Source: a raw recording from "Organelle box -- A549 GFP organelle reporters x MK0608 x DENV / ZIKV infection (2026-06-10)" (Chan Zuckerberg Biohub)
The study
Live A549 human lung adenocarcinoma cells carrying one GFP organelle marker and one mCherry virus reporter are filmed with or without dengue or Zika virus, and with MK-0608, an inhibitor of viral genome replication, or its solvent DMSO.

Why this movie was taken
It is one field of many from a condition-by-marker collection, not chosen for what it shows. These cells are uninfected and treated with 30 µM MK-0608 (well 06), a control for the drug without virus. Top left: GFP-tagged G3BP1, a stress granule marker (maximum projection, which may not span the whole cell depth). Top right: label-free phase, one plane. Bottom left: mCherry pAL40, a dengue infection sensor; from general knowledge, such sensors are anchored in the endoplasmic reticulum and move into the nucleus when cut by the viral protease. Bottom right: merge, GFP green, mCherry magenta. Spinning-disk confocal, 0.352 µm per pixel; four frames, at 0, 6, 12 and 18 h after the first. Cells can move, divide or detach unseen between frames. Fluorescence is shown at gamma 0.7 with fixed contrast, and the brightest parts can saturate; bleaching, drift and focus are uncorrected.

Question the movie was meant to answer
Without virus but with the drug, how are G3BP1 and the sensor distributed in the cells, and does either change over 18 h?

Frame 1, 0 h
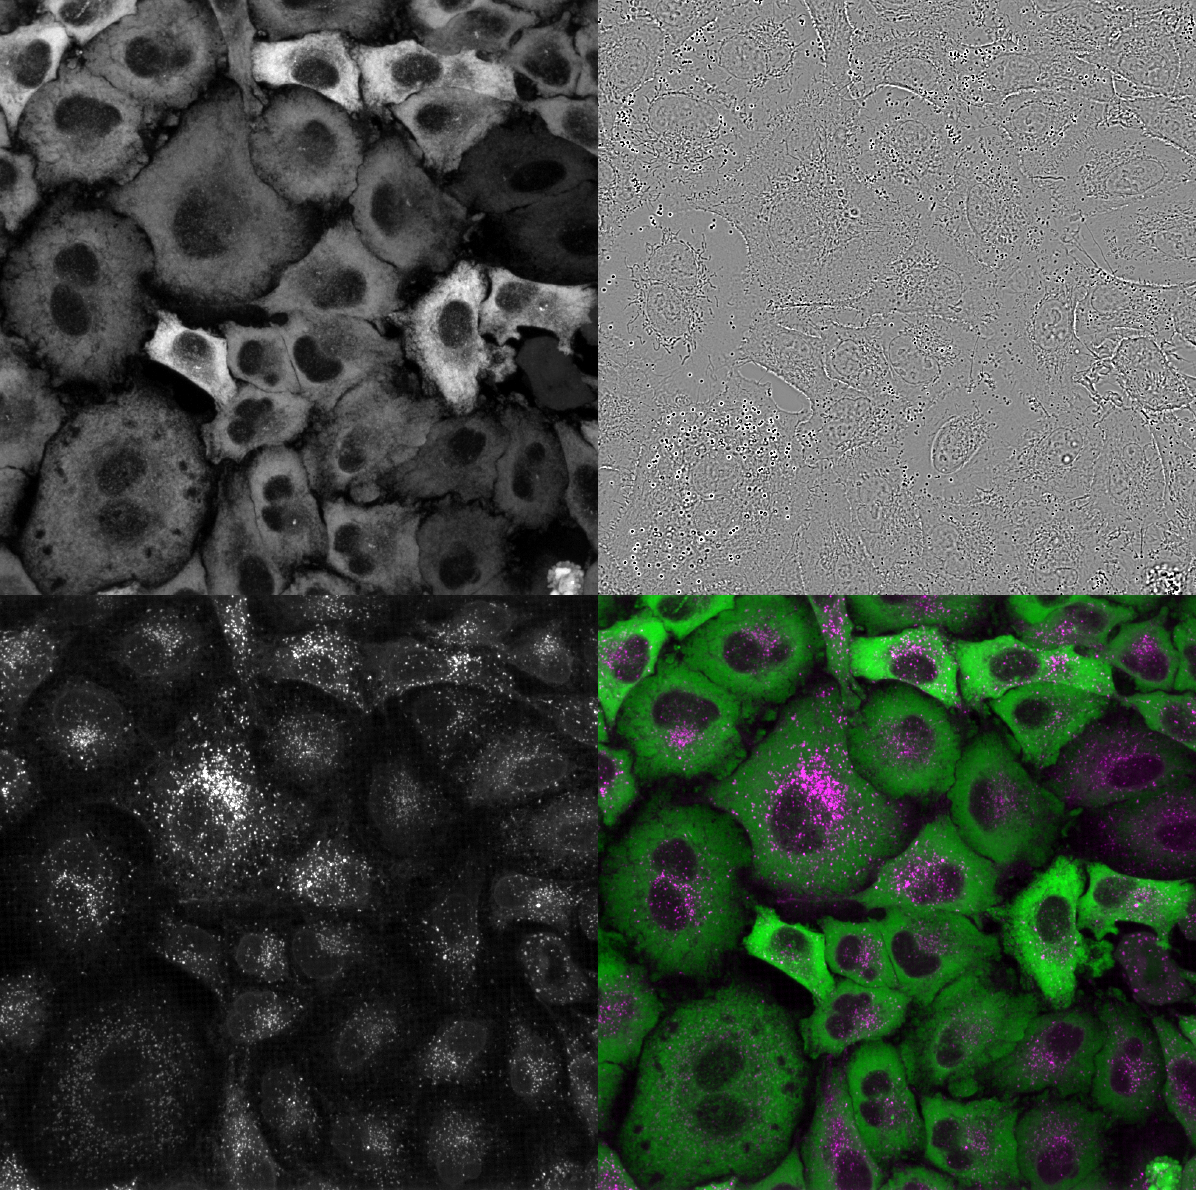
These A549 cells are in an unstressed, uninfected-looking state, and at least one is probably already dividing. G3BP1 is a cytoplasmic RNA-binding protein. In other work, mRNAs released from polysomes drive it to condense into stress granules [PMC10824102]. Here it fills the cytoplasm almost evenly, is several-fold weaker in most nuclei, and forms only a few tiny specks, so translation is probably not broadly arrested. Its level varies widely between neighbours, probably from unequal transgene expression. One weakly expressing cell lacks a dark interphase nucleus, while its sensor puncta ring an empty core, as expected in mitosis. A knobbly, very G3BP1-bright body at the field's edge is probably a dead cell.

The sensor should stay anchored in the ER until dengue protease cuts it and its mCherry part enters the nucleus. A faint haze outlines many nuclei, as expected for ER and nuclear envelope, and is about as weak over nuclei as beside them, so no nucleus has filled. Much of the sensor, however, sits in puncta clustered beside the nucleus. These may be lysosomes or autophagic bodies, where mCherry resists acid quenching [PMC3931630], or sensor aggregates; no marker here decides.

MK-0608 is a nucleoside analogue aimed at the viral polymerase, so with no virus the film tests whether the drug itself disturbs either reporter. Several cells are very large or have two or lobed nuclei, suggesting past failed division. Such nuclei also occur in uninfected DMSO fields of this experiment, so they do not need the drug. One giant cell has round inclusions that exclude G3BP1, probably vacuoles or lipid droplets.

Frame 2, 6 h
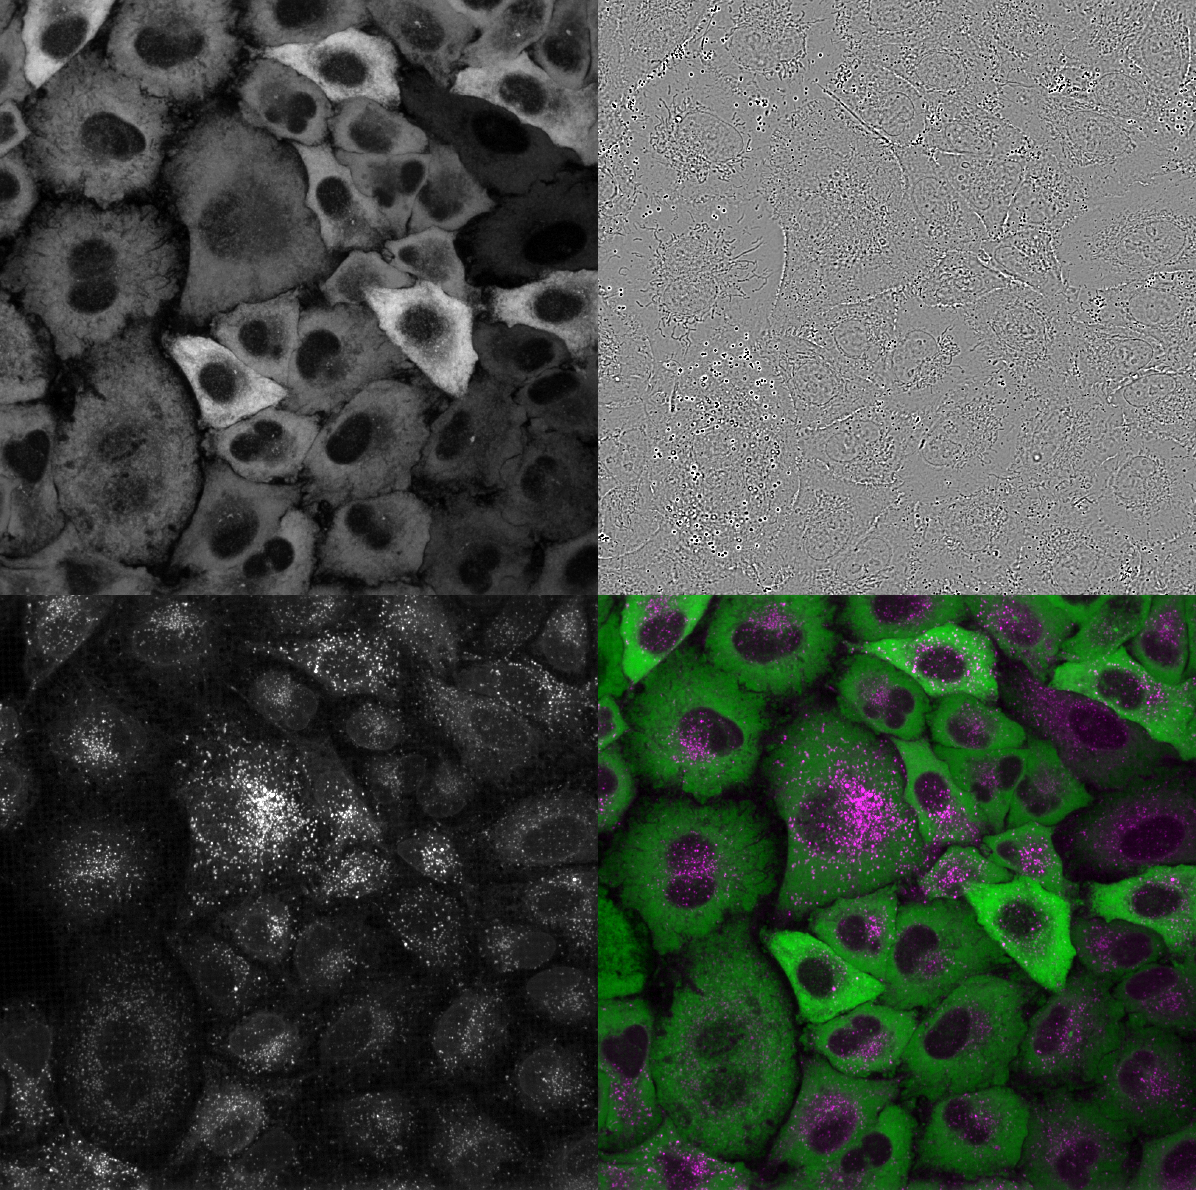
Cells have probably divided in the drug while both reporters kept their distribution. Beside the heavily punctate large cell, about four broad cells at 0 h have given way to about seven smaller ones, several lying as matched neighbours. Two of these, both rich in puncta, may be daughters of one punctate cell seen there earlier, though migration could also explain part of the change. The weakly G3BP1-expressing cell that lacked a nucleus at 0 h is replaced by two equally weak neighbours, each with a clear nucleus, as expected if its mitosis finished between frames. The G3BP1-bright dead body is gone, probably detached.

G3BP1 stays diffuse in the cytoplasm, with only rare specks, so there is no sign of a sustained stress response; granules that formed and dissolved between frames would be missed. The sensor remains in perinuclear puncta, still densest in the same large cell, and no nucleus fills with mCherry. Spots crossing some nuclei, as in the binucleate cell, probably lie above or below them.

The binucleate cell keeps both nuclei. The giant cell is narrower, and its G3BP1-free inclusions are no longer distinct. Refractile granules persist in phase there, so the inclusions may have shrunk, moved or left the imaged depth.

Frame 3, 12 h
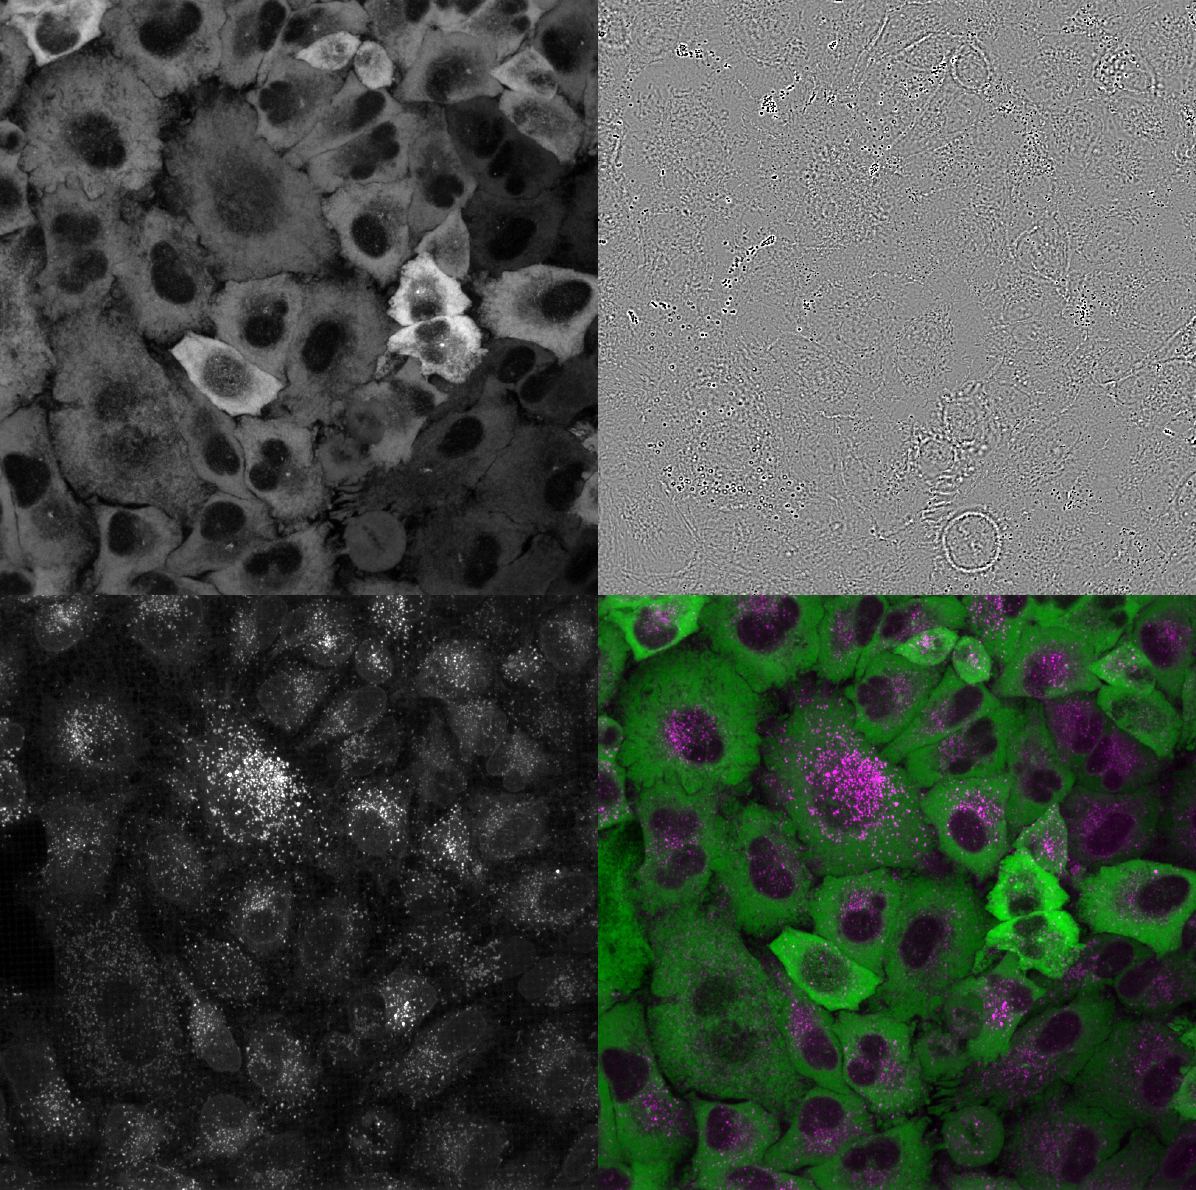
Cells are dividing in the drug, and one is caught in mitosis. Below the middle of the field, a rounded cell about 21 µm across, with a bright phase rim, has G3BP1 throughout its body, no interphase nucleus, and a thin bar about 13 µm long that excludes G3BP1. The bar is probably a metaphase plate seen edge-on. Two small, strongly G3BP1-positive cells share a border where one equally bright cell lay at 6 h, so they are probably its daughters, though division itself fell between frames. Another small bright pair near the top may have the same origin. MK-0608 therefore does not appear to block entry into mitosis here, but no division rate can be judged.

Between the first pair and the rounded cell, two similar small round cells touch each other, each with a compact, irregular G3BP1-poor core and a blebbing edge. They are probably sisters finishing division. Blebs accompany cytokinesis as well as apoptosis in other work [PMC5709380], so dying cells are not excluded. In the strongly G3BP1-positive cell beside the giant cell, G3BP1 signal over the nucleus has risen from about a tenth to about a third of that in the cytoplasm, through nuclear entry or a change in cell thickness.

Elsewhere G3BP1 stays diffuse, with isolated specks in a few cells, including the first bright pair, but no widespread granules. The sensor remains punctate, heaviest in the same large cell, and fills no interphase nucleus, so neither reporter shows a population-wide shift.

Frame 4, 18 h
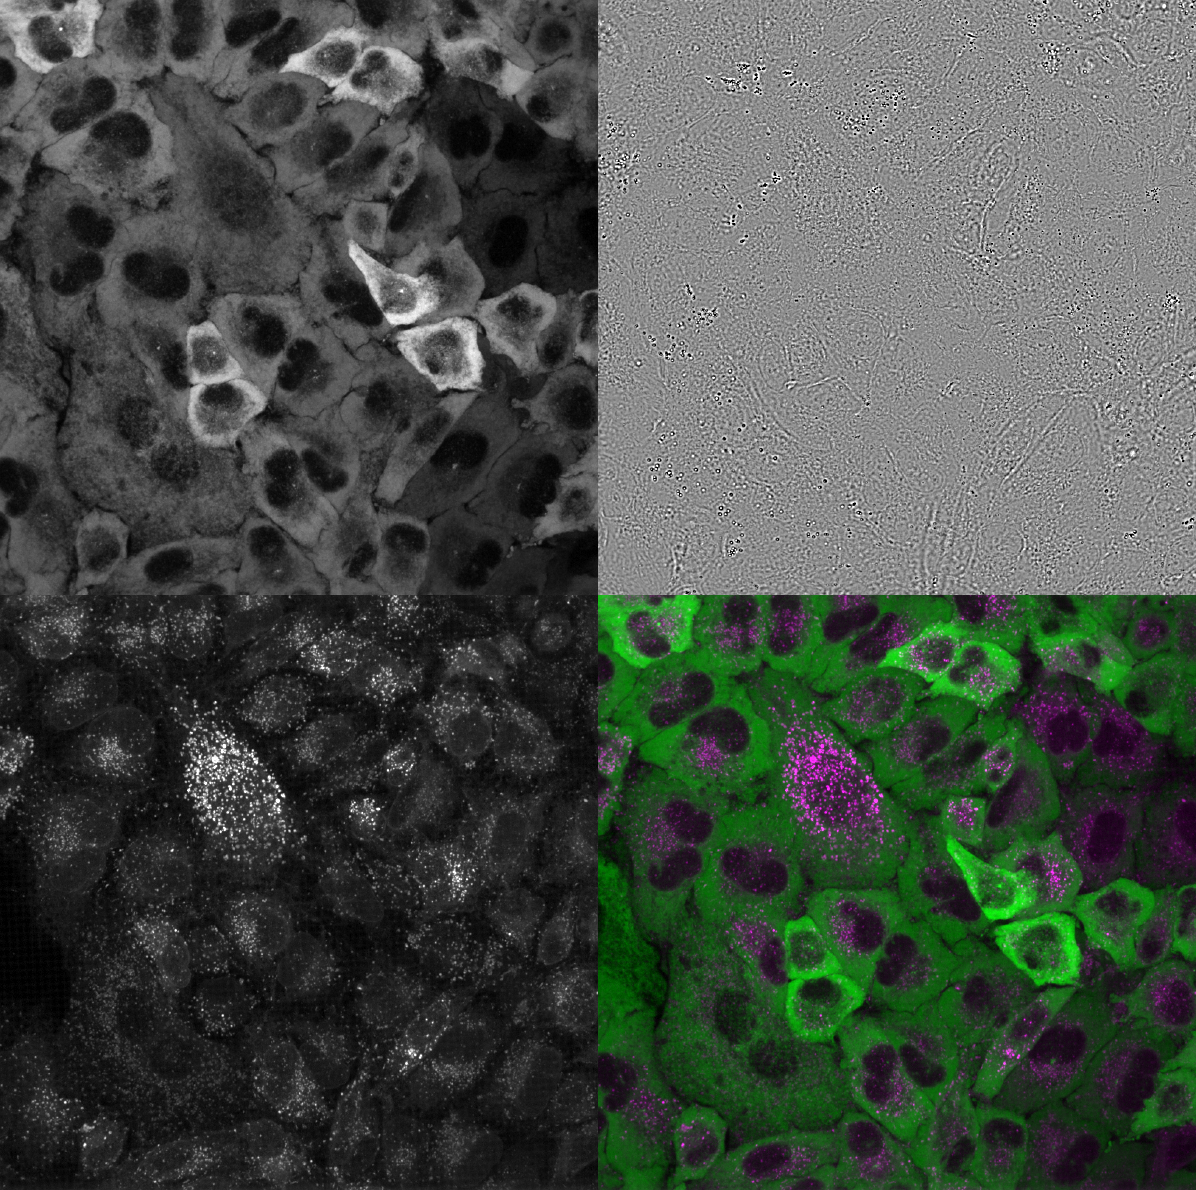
Proliferation continues in the drug. The strongly G3BP1-positive single cell beside the binucleate giant cell has been replaced by two smaller, equally bright cells sharing a border, almost certainly daughters of a division between frames. The earlier bright pair has spread and partly separated, and the pair near the top has enlarged and flattened, as expected of daughters re-entering interphase. The metaphase-like rounded cell is no longer there; two neighbouring cells nearby may be its daughters. The small blebbing cells have given way to flat, nucleated cells with no obvious debris, which fits newborn daughters better than dying cells, although they cannot be followed individually. Where a single broad, flat cell lay next to the heavily punctate cell at 12 h, two now lie side by side, so some of the larger cells probably divide too.

G3BP1 stays diffuse, with only isolated specks, arguing against sustained stress at the sampled times. Sensor puncta in the large cell are less tightly clustered and more evenly spaced, although their overall spread is little changed, perhaps because vesicles redistributed as it reshaped. Some nuclei show a faint mCherry haze, as in every earlier frame and no stronger relative to the cytoplasm than at 6 or 12 h, so there is no sign of sensor activation over 18 h.

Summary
G3BP1 is a cytoplasmic RNA-binding protein that, in other work, condenses into stress granules when translation stalls. The sensor is thought to stay in the ER until viral protease releases mCherry to the nucleus, as in similar reporters [PMC9640912]. MK-0608 targets viral replication, so these uninfected cells show only how the reporters behave with the drug present.

At 0 h G3BP1 filled the cytoplasm and largely spared the nuclei, with a few specks, while the sensor formed perinuclear puncta over a faint haze that outlined nuclei; one weakly expressing cell was probably in mitosis. At 6 h both patterns persisted, that cell had been replaced by two, and broad cells beside the heavily punctate one had given way to more, smaller cells. At 12 h a rounded cell with a bar excluding G3BP1 was probably in metaphase, a touching, blebbing pair was probably finishing division, and bright pairs looked newly divided. By 18 h another strongly G3BP1-positive cell had been replaced by a similarly bright pair, earlier pairs had spread, and the field was more crowded. Proliferation therefore continued, probably with migration contributing, while neither reporter switched state. In one heavily punctate cell the sensor cluster loosened by 18 h.

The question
In uninfected, drug-treated cells, G3BP1 is diffuse in the cytoplasm, varies in level between cells and is largely excluded from interphase nuclei. The sensor is mostly in perinuclear puncta, with a weaker haze. All four frames show this, and neither protein shifts across the population: no field of stress granules forms and no nucleus fills with mCherry. The sensor haze stays about equal over nuclei and beside them. In a dengue-infected DMSO field filmed the same way, G3BP1 granules appear and most nuclei fill, so both changes would have been visible here. Individual cells do change, around division (all intervals) and in the large punctate cell (18 h).

The movie answers the question for the sampled times, but granules lasting under 6 h could be missed, faint nuclear haze cannot be separated from overlying signal, and brightness changes are unreliable. Two uninfected DMSO fields of one well show the same diffuse G3BP1, punctate sensor and continuing division, so no feature here points to the drug; small effects on level or division rate would need more wells.

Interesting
1. The sensor is largely punctate (all frames), and the puncta become more evenly spaced in one large cell by 18 h. The same puncta occur with DMSO, so the drug is not required. In the dengue-infected DMSO field the cytoplasmic haze fades as nuclei fill while many puncta remain, suggesting that the haze is the cleavable ER pool and the puncta a protected one. They may be mCherry persisting in lysosomes after ER turnover, or aggregates. The pattern is certain, its identity is not. Test with LAMP1 and ER markers, autophagy inhibition, and blots for free mCherry.

2. Nuclear exclusion of G3BP1 looks weaker around division. In the bright cell beside the binucleate giant, signal over the nucleus is about 0.1 of the cytoplasm at 0 and 6 h and 0.3 at 12 h; by 18 h it is a pair, one with a grey nucleus and one with a darker one. G3BP1 might enter nuclei near mitosis, but changes in cell thickness could explain it. Confidence is low. Test with five-minute z-stacks and a nuclear-envelope marker.

3. Giant and binucleate cells persist beside dividing cells. The giant keeps two nuclei throughout, and the binucleate cell above it probably does too, although it moves and reshapes between frames. This suggests failed cytokinesis and polyploidy that predate the movie; lobed and multiple nuclei also occur with DMSO. Confidence is moderate. Test by measuring DNA content and tracking lineages in drug, DMSO and parental cells.

